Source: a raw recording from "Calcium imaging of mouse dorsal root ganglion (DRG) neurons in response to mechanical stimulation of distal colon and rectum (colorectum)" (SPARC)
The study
The authors keep mouse DRGs (T12 to S1) connected to the colorectum ex vivo in warm Krebs solution, stimulate the colorectum mechanically (distension, mucosal shear) and then chemically, and image the ganglia to find which neurons respond and where they lie.

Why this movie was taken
It is one of many routine recordings, not chosen for its content. It shows an L5 DRG of mouse 20200901 (saline group; sex and age not given) during graded colorectal distension (steps from 15 to 60 mmHg, read from the file name). "Lyr2" probably means a second focal layer. VGLUT2 neurons express GCaMP6f (brighter when calcium rises); widefield. Only a small share of a ganglion's neurons serve the colon. Left: fluorescence, reduced in size. Right: same field aligned, each spot's rise over baseline relative to its surroundings (black none, white 5%), lightly smoothed; it hides field-wide changes, and movement, focus shifts or debris can light it up. Rings or crescents there are probably dust. 175 frames, one in 7 of 1225, so brief events can be missed. No time stamps (complete recordings last about 30 to 35 s), stimulus times or scale.

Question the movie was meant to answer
Do any neurons in this ganglion change their calcium signal during colorectal distension, and if so, which, where and when?

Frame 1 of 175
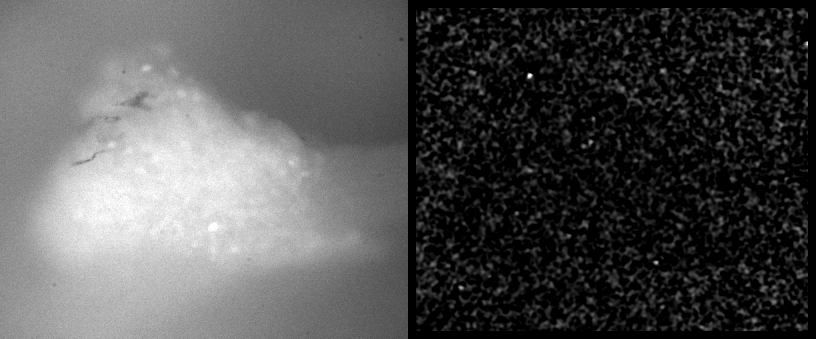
This L5 dorsal root ganglion houses the cell bodies of sensory neurons, each of which sends one axon branch to the periphery and one to the spinal cord. A few may have endings in the colorectal wall, where stretch opens mechanically gated channels and triggers spikes. Spikes that reach the soma open voltage-gated calcium channels, and GCaMP6f in the VGLUT2 neurons reports the calcium entry. Graded distension asks which neurons respond and at what pressure: low-threshold afferents should join early, high-threshold ones only near the noxious range. In mice, colorectal input runs mainly through thoracolumbar and lumbosacral ganglia (L6 and S1 especially), so L5 may contain few or no responders.

At present the ganglion looks to be at rest. Its packed somata merge into a diffuse glow, with scattered brighter cells and one outstanding soma near the lower margin. That brightness alone could mean high GCaMP expression, raised resting calcium, injury or simply good focus. The dark branching streaks are probably pigment cells or vessels on the capsule. No soma clearly rises above baseline: the relative-change map is mostly noise, and several of its pinpoints lie by dark specks, one of them off the ganglion, so they are probably debris.

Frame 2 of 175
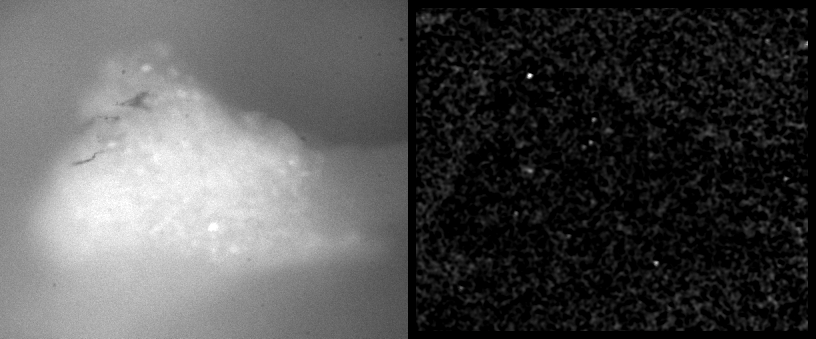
The ganglion still appears to be at rest, with no soma newly brightening between these two frames. A small patch shows in the relative-change map on the flank of the ganglion just below the lowest dark streak. It stands about 2% above its surroundings and was already there in the noisier first frame, so it did not start now. No obvious bright cell lies beneath it. It could be one neuron still clearing calcium from firing before the recording began, or an edge effect beside that streak. The sharpest pinpoints stay where they were, and the few small ones over the mid-ganglion are smaller than a typical soma here, so they are probably debris.

The somata, including the bright one near the lower margin, look a little crisper, but many sharpen together, which suggests focus or lower image noise rather than shared firing. With pressure timing unknown, this quiet may simply precede the distension.

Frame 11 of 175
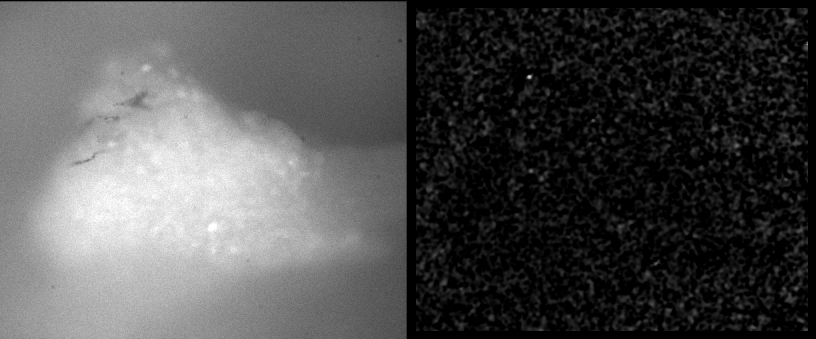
The ganglion starts to be pulled sideways while its neurons stay quiet over these roughly 1.5 to 2 s, if the recording is complete. It lies still at first, then in the last few frames moves against the dark specks that sit in the light path, by a fraction of a soma's width. Distension tugging on the attached nerves is the likely cause: two other recordings of this ganglion, at other focal layers under the same protocol, show the same displacement beginning at the same point. That makes this probably the first pressure step, although no pressure trace confirms it.

The patch below the lowest dark streak persists, then weakens to roughly half as the movement begins. The pinpoints fade at the same time, including one beyond the ganglion. The movement may therefore explain its fading, but a neuron finishing an earlier calcium signal remains possible. A few faint flecks near the ganglion's far shoulder, by its bright marginal somata, are too weak and brief to count as a response.

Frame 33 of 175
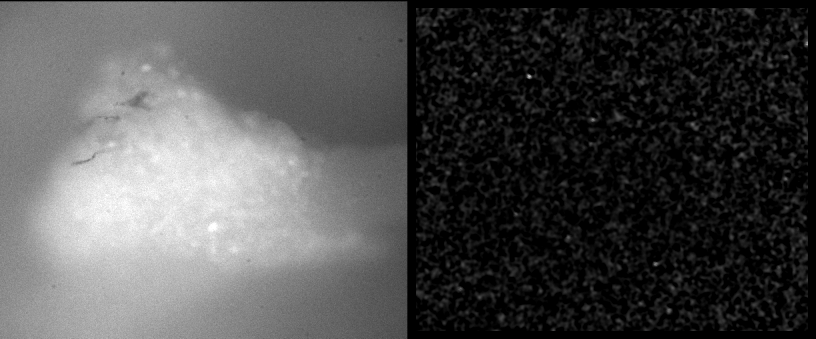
The ganglion is held displaced for most of these roughly 4 s, if the recording is complete, and then slips back almost to where it started. If this displacement is the pull of the first and lowest pressure step, no neuron answers it clearly.

The one site worth watching is a neuron-sized patch on the rim of the far shoulder. It builds weakly over about 2 s late in the interval, peaks as the tissue begins to slip back, and is fading but still present now. A neuron firing a few spikes could give such a slow, small GCaMP6f rise. Its peak during the return, however, is also what slight movement of that edge would produce, and no soma visibly brightens there.

The outstanding soma near the lower margin flickers faintly without building up. The patch below the lowest dark streak goes out early in the interval while the ganglion is still displaced, and the remaining pinpoints over the ganglion hug dark specks, so they are probably debris.

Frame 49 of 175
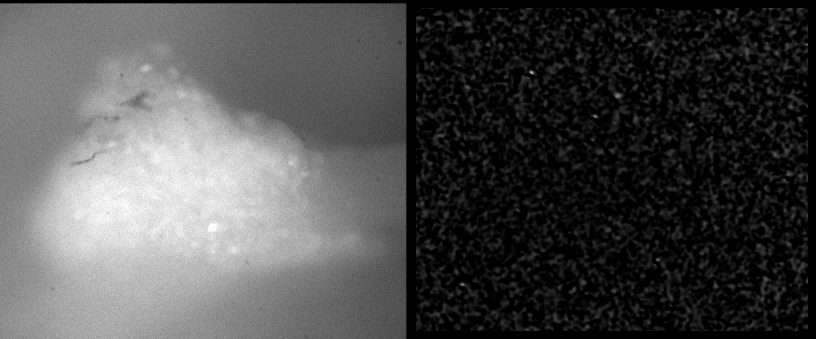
The ganglion completes its return to rest and is then pulled aside a second time, while a possible response begins on its sloping edge over these roughly 3 s, if the recording is complete. The new displacement starts about halfway through and is still held. Other recordings of this ganglion under the same protocol repeat it at the same point, so it is probably the second pressure step.

The possible response is a soma-sized patch between the apex of the ganglion and its far shoulder. It has no dark speck beside it. It emerges weakly around the start of the displacement, strengthens unevenly and is clearest at the very end, so a neuron starting to fire is plausible. The rise is only about 2%, no soma there visibly brightens, and a sloping edge is where movement most easily mimics calcium, so it needs to outlast this pull. It lies apart from the earlier rim patch, which fades away.

The pinpoints nearly vanish, then return as slightly displaced slivers, all beside dark specks and one off the ganglion, as expected when tissue slides past fixed debris.

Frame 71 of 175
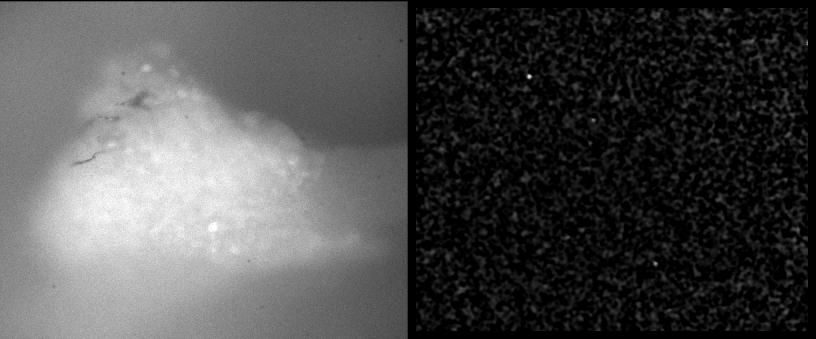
Two sites on the sloping edge carry weak calcium-like signals while the ganglion is held displaced, over these roughly 4 s (if the recording is complete). The neuron flagged last time drops from its brief peak but stays about 2% above its surroundings through most of the interval, flickering in and out of the noise.

The stronger candidate is a soma-sized patch closer to the apex, among the bright marginal somata. It climbs over about 3 s to roughly 3% and falls by about half in the last half second. A neuron firing for a few seconds could produce this ramp in GCaMP6f, with calcium then pumped out of the soma.

The tissue stays in its second displaced position until about two-thirds of the way through, then slips back toward rest. The stronger patch peaks during that slip, and a small tilt or refocusing of the slope could contribute, so neither site is secure. If the displacement reflects the second pressure step, neither signal starts cleanly with it. Elsewhere the neurons stay quiet, and the pinpoints off the tissue, where no neurons lie, follow the movement.

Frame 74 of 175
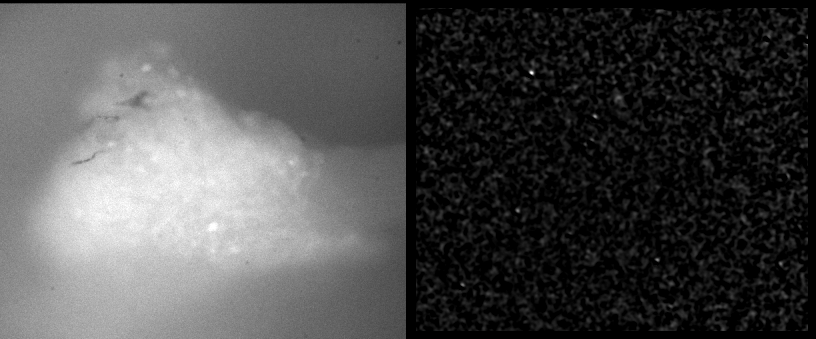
The ganglion is being pulled aside a third time, after almost returning to rest, and the two weak sites on its sloping edge are still faintly active. Over these roughly 0.5 s, if the recording is complete, the tissue moves off abruptly and pinpoints brighten together beside dark specks on and off the tissue, as fixed debris does when the ganglion slides past it. Repetition at the same point in other recordings of this ganglion favours a third pressure step.

The site between the apex and the far shoulder shows a faint soma-sized patch that is a little brighter now. It has stood slightly above background for several seconds, so this looks more like a fluctuation of a weak signal than a new onset. The site nearer the apex is fading from its peak. Calcium clearing from a neuron that fired earlier would fade in this way.

The same edge is also where movement misleads most, and no soma visibly brightens on the slope, so both remain weak candidates. Elsewhere the neurons stay quiet.

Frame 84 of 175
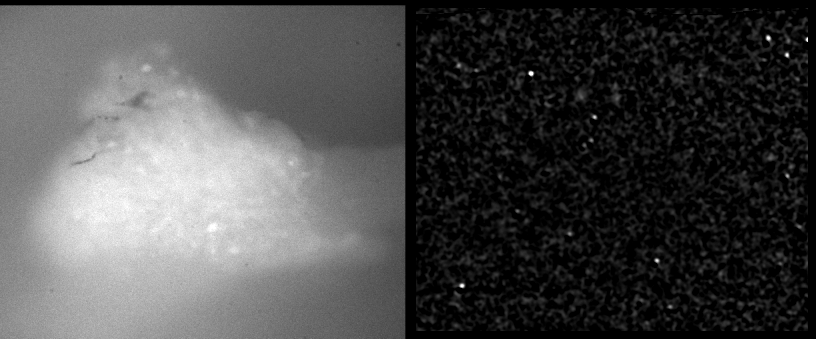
The ganglion is held in its third displaced position, further out than in the first two, while the weak signals on its sloping edge diverge over these roughly 2 s, if the recording is complete. Displacements that come at regular intervals and grow each time are what stepped distension pulling through the nerves would produce.

The site nearer the apex has returned to background in the first half, completing a rise and fall of about 5 s. That course suits a neuron that fired for a few seconds and then cleared its calcium. The site between the apex and the far shoulder stays weakly above background, flickering, and is more distinct again at the end. A second faint patch shows then closer to the apex, slightly apart from the faded site and too weak to separate from noise.

Neither signal follows the pull: one ends while it is increasing, and the other started before it. Sideways movement alone therefore explains them poorly, but at 2 to 3% on a slope, slow tilt remains possible. Elsewhere the neurons stay quiet.

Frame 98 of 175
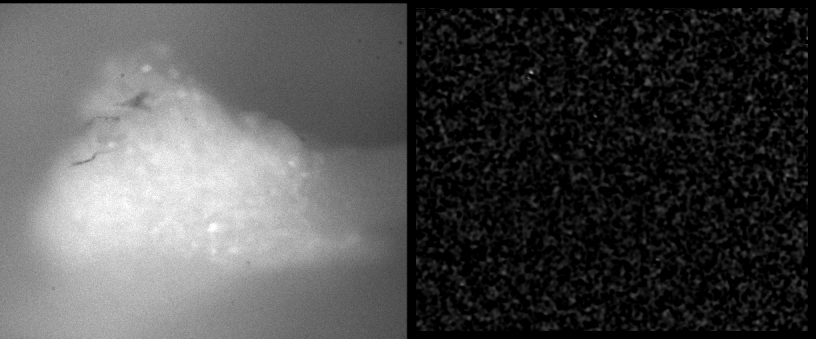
The ganglion's neurons fall fully quiet over these roughly 2.5 s, if the recording is complete, as the last weak signal on the sloping edge drains away. The site between the apex and the far shoulder loses half its strength within about half a second, then fades unevenly into the noise by the end. Including the earlier views, it has stayed slightly raised for roughly 8 s. That is slow enough for a neuron firing sparsely and clearing its calcium, but slow tilt of the slope would look similar.

The clearest event is mechanical. The ganglion holds its third displaced position for most of the interval, then within about half a second slips partway back toward rest. The pinpoints beside dark specks, on and off the tissue, weaken together and almost vanish, leaving a small split remnant near the apex. Release of the pull from the colon is the likely reason, since the same slip recurs at this point in other recordings of the ganglion. No neuron visibly brightens with it.

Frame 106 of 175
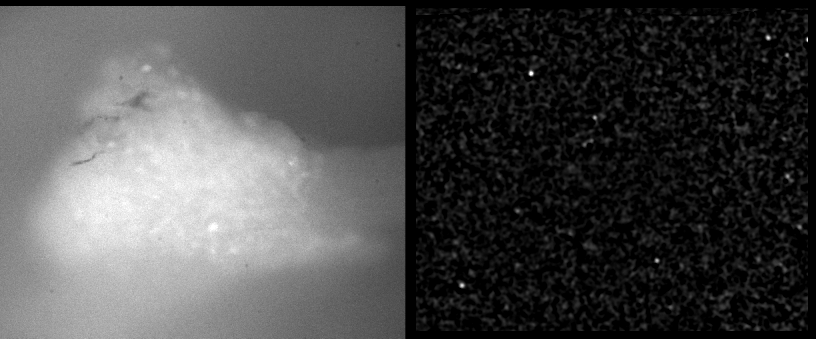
The ganglion's neurons stay quiet over these roughly 1.5 s, if the recording is complete, and the only clear event is a fourth and abrupt displacement of the tissue. For most of the interval the ganglion rests near the position it had slipped back to. Then, within about 0.2 s, it jumps further than it has yet moved in one step, and pinpoints brighten together near the apex, over the mid-ganglion and well outside the tissue. Spots off the ganglion cannot be sensory somata, and those over it are smaller than a typical soma, so debris sliding against the tissue explains them better than synchronous firing.

The jump is probably the fourth and strongest pressure step tugging through the attached nerves. In earlier work with this preparation, distension came as four steps of 15, 30, 45 and 60 mmHg lasting 5 s each (PMC6513768). Four displacements have now come at roughly even intervals, repeated in other recordings of this ganglion. Bath flow or a bump would be unlikely to repeat so exactly. The sloping edge shows no returning soma-sized patch.

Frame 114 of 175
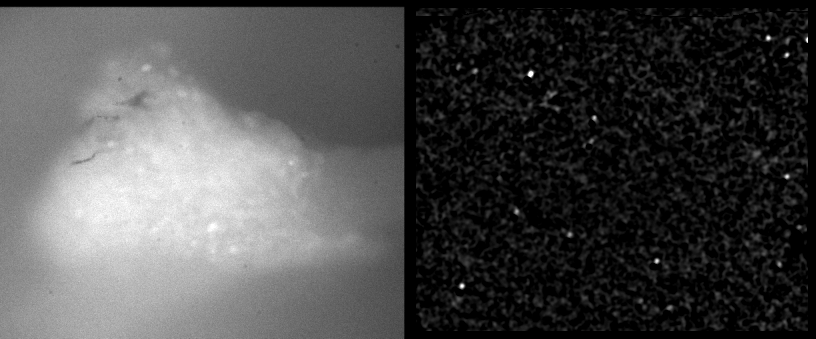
The ganglion is pulled further aside while its neurons stay quiet over these roughly 1.5 s, if the recording is complete. The abrupt displacement has held and grown in small steps to the largest so far, approaching a soma's width, as the pinpoints beside dark specks, on and off the tissue, persist or strengthen. Sustained tension through the attached nerves from a distended colon fits best: this is the fourth and largest of the regular pulls, and it runs the same course in other recordings of the ganglion. If it marks the highest pressure, no afferent soma in focus has answered in its first 1.5 s or so.

Two new features fit that movement. Faint slivers build up along the uppermost dark streak near the apex, as expected if this probable vessel or pigment cell slides slightly. A weak, soma-sized patch appears in the last few frames beyond the far shoulder, near the edge of what is probably the nerve or root leaving the ganglion. The same site lights up during this displacement in the other recordings too, and that trunk should hold mainly axons, so edge movement explains it better than a firing soma. The outstanding soma near the lower margin shows no rise.

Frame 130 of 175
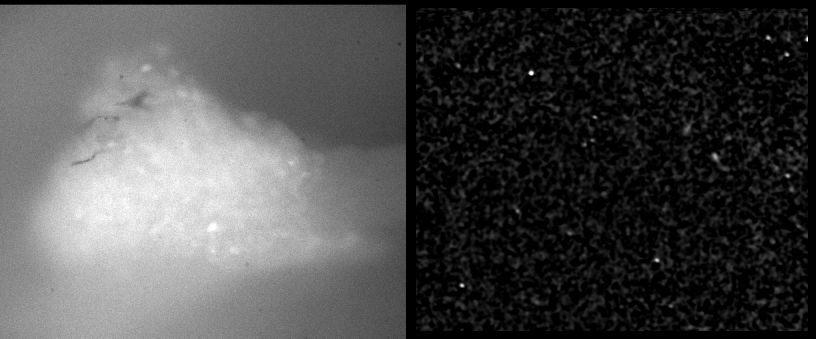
One neuron at the rim of the far shoulder, beside its bright marginal somata, is probably starting to fire, and it is the best candidate so far. Its soma-sized patch emerges at about frame 119 and strengthens at the same spot for about 2 s, if the recording is complete, reaching roughly 3 to 4% above its surroundings. Repeated spikes that let in calcium faster than the soma clears it would give such a ramp. The rise starts some 2.5 s into the fourth and largest displacement, and the cell showed nothing during the first three. A high-threshold afferent would behave so; in earlier functional recordings L5 held under 1% of lumbosacral colorectal afferents, all high-threshold (PMC6513768). The delay is long for a simple response to a pressure step.

A weaker, elongated patch higher on the same shoulder begins at about the same time. The ganglion holds its displaced position while both start, then slips partway back in the last frames as the debris pinpoints and streak slivers weaken. Slight refocusing of the shoulder with that slip could add to the final brightening, but neighbouring somata there do not brighten with it.

The patch beyond the shoulder weakens and partly returns, as edge movement would. Elsewhere the neurons stay quiet.

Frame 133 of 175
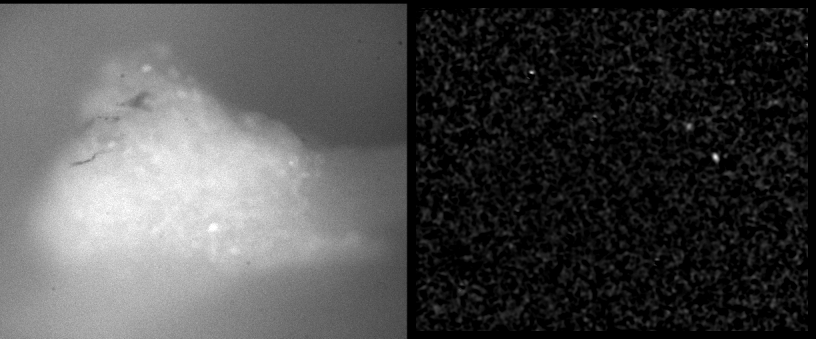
The neuron at the far-shoulder rim raises its calcium signal further, making it the strongest sign of afferent firing so far. Over roughly 0.5 to 0.6 s, if the recording is complete, its patch stays in place in every view, brightens and loses its faint tail, becoming a compact, slightly oval spot the size of a small soma. Its fluorescence now stands nearly 5% above its surroundings. Continued spiking could do this, by letting calcium in faster than the soma clears it.

The weaker patch higher on the same shoulder also persists and strengthens, so a second neuron may be active. Meanwhile the ganglion keeps slipping back from its fourth displacement, which probably marks release of the strongest pressure step, and debris pinpoints on and off the tissue fade together. A sideways-shift artefact should have weakened with them, so that explanation loses ground. A refocusing of the whole shoulder should have changed its other somata, and these stay flat. The signal grows while the pull relaxes, so it began under tension but is not simply following pressure. Lasting discharge, or contraction of the emptying colon, could sustain it.

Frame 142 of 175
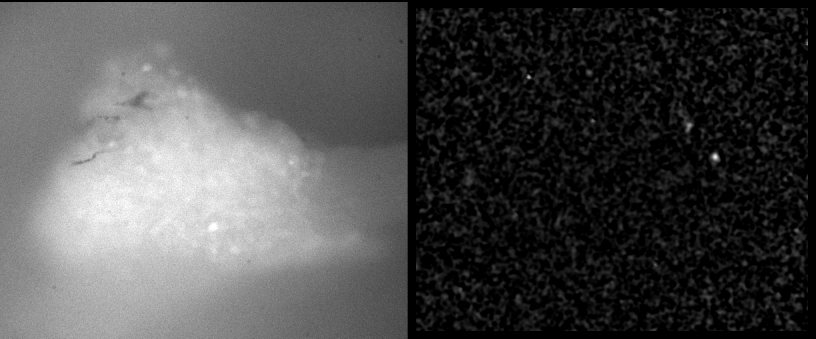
The neuron at the far-shoulder rim now holds its apparent calcium rise at a plateau. Its patch stays compact and in place over about 1.5 to 2 s, if the recording is complete, at roughly 5% above its surroundings, with only small flickers. GCaMP6f in a soma that had stopped firing would usually be expected to dim noticeably in that time, so continued spiking, with calcium entry roughly matching clearance, is plausible, though slow calcium clearance could also prolong the signal. The ganglion has by now slipped almost back to rest, so the strongest pull is probably over. Firing at this stage would be an after-discharge, a reply to contraction of the colon, or activity unrelated to the distension.

The patch higher on the shoulder persists too, holding steady, then strengthening to a peak near frame 140 and staying elongated. This differs from the steadier rim signal, which mildly favours a separately active neuron. In another recording of this ganglion at a different focal layer, a compact signal appears at almost the same spot, which supports a cell there.

The debris pinpoint near the apex stays weak without either patch following it, and neighbouring shoulder somata do not change, so neither sideways movement nor a held focus change explains the rim signal well.

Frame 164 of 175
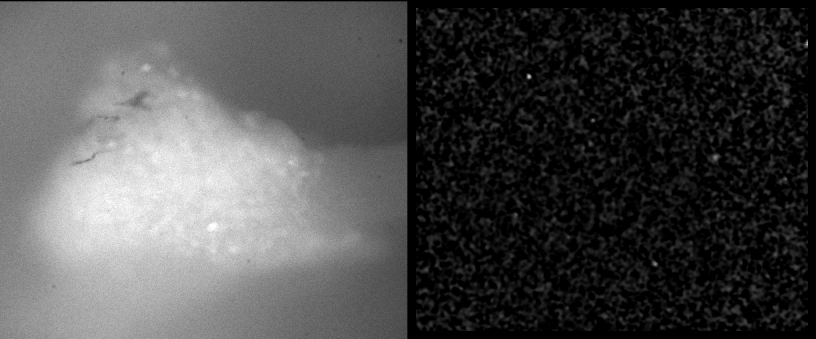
The neuron at the far-shoulder rim is probably clearing its calcium after firing less or stopping. Over about 4 s, if the recording is complete, its compact patch holds near its plateau for the first third, dims over the next 1.5 s or so, recovers slightly, and remains at about half its plateau at the same place. A slow ramp, a plateau and a gradual decay make a plausible GCaMP6f response, with pumps and exchangers removing calcium once entry falls. The small late recovery could be a last few spikes.

The patch higher on the shoulder stays elongated, holds through the first half, then fades unevenly close to the noise by the end. Two afferents losing the same stimulus could do this, as could a shoulder tilting back, so their joint fading weakens the case that the second neuron was separately active. Against tilt, neighbouring somata on the shoulder keep their brightness and sharpness.

The ganglion hardly moves in this interval, and debris pinpoints near the apex and lower margin persist or strengthen slightly as the patches fade, so sideways movement explains the decay poorly. The displacement had relaxed well before the decay began, so falling pressure alone does not time it; adaptation or the end of a colonic contraction could, but neither can be checked here.

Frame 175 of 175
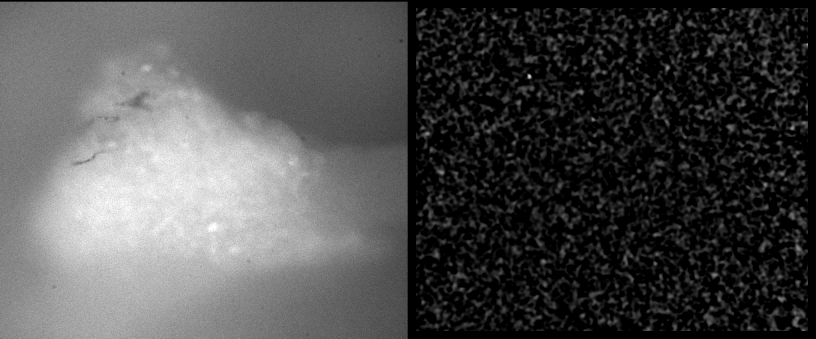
The neuron at the far-shoulder rim has finished its apparent response, its calcium signal back within the noise. Its patch is still visible about 0.4 s into this last stretch of roughly 2 s (if the recording is complete), then fades over about a second and does not return. The debris pinpoints near the apex and lower margin persist well after it, so sideways movement again fails to explain its loss. The coarser grain in the final view covers the whole field, including areas without tissue, so it reflects image noise, not neurons firing.

Overall, this L5 ganglion offers one plausible responder, with a rise, plateau and decay lasting roughly 8 to 10 s, a weaker neighbour, and fainter transients on the slope earlier. That fits a sparse colonic supply, though out-of-focus or weakly firing neurons could be missed. The tissue displacements suggest four pressure steps, and the rim neuron began late in the fourth and peaked after it. Without a pressure record and a repeat response from the same cell, the signal cannot be firmly assigned to distension or given a threshold.

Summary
Sensory neurons in this L5 ganglion send axons to the periphery and spinal cord. If one supplies the colorectum, wall stretch can open mechanically gated channels and trigger spikes; calcium then enters its soma and GCaMP6f brightens. Times below assume a complete 30 to 35 s recording.

The ganglion was pulled sideways four times, at about frames 9 to 33, 40 to 68, 73 to 97 and 106 to 131, further on average each time and farthest in the last. Two other recordings of the same ganglion repeat this course almost frame for frame. In earlier work with this preparation, distension came as four 5 s steps of 15, 30, 45 and 60 mmHg (PMC6513768), so the pulls probably mark those steps.

During the first three, the neurons gave only weak, slow signals of 2 to 3%, on the shoulder rim (peak near frame 30) and at two sites on the slope (frames 38 to 90 and 50 to 78). At about frame 119 (20 to 24 s), late in the fourth, one neuron at the far-shoulder rim began a clearer rise. It reached about 5% by frame 133, held until about 150, and was lost in noise by about 170, lasting 8 to 10 s in all. Repeated firing followed by calcium clearance would explain this course. An elongated patch higher on the shoulder rose with it, reached about 3% and faded earlier.

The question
The movie answers this partly. One neuron at the rim of the far shoulder, beside its bright marginal somata, probably changed its calcium signal, from about frame 119 to 170. It was silent during the first three probable pressure steps, began about 2.5 s into the fourth, and peaked after that pull was released. A second neuron higher on the shoulder is possible, and the weak slope signals are doubtful. The outstanding bright soma showed no rise.

Sideways movement explains the rim signal poorly, because debris pinpoints changed independently of it. Refocusing is also unlikely as the main cause, because neighbouring shoulder somata stayed within about 1%. Whether distension caused it is open: the onset was late, and the same site did not respond in the other two recordings, one of which was focused away from it. Missed weak, brief or out-of-focus responders prevent calling the rest unresponsive.

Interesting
1. The rim neuron began firing late in the strongest pull and outlasted it. This could be a high-threshold afferent with persistent discharge, or an answer to colonic contraction as the colon emptied. In earlier recordings all seven L5 colorectal afferents, of 791 in total, were high-threshold (PMC6513768). Confidence is low. Synchronised pressure recording and repeated steps at fixed focus would test it, with nerve block to abolish true afferent input.

2. The ganglion's movement may serve as a built-in stimulus clock. Four growing, regularly spaced displacements recur in all three recordings of this ganglion, and a mucosal shear recording of another ganglion lacks them. I am confident of the movement and fairly confident that distension drives it. Recording pressure and filming the colon simultaneously would settle this.

3. The patch higher on the shoulder and a slope site each have a counterpart at almost the same place in a deeper or shallower recording, at different times relative to the pulls. They may be neurons that fire irregularly rather than with pressure, or edges that repeatedly mislead. Confidence is low. Recording without distension, with focal stacks and colonic retrograde tracing, would distinguish these.

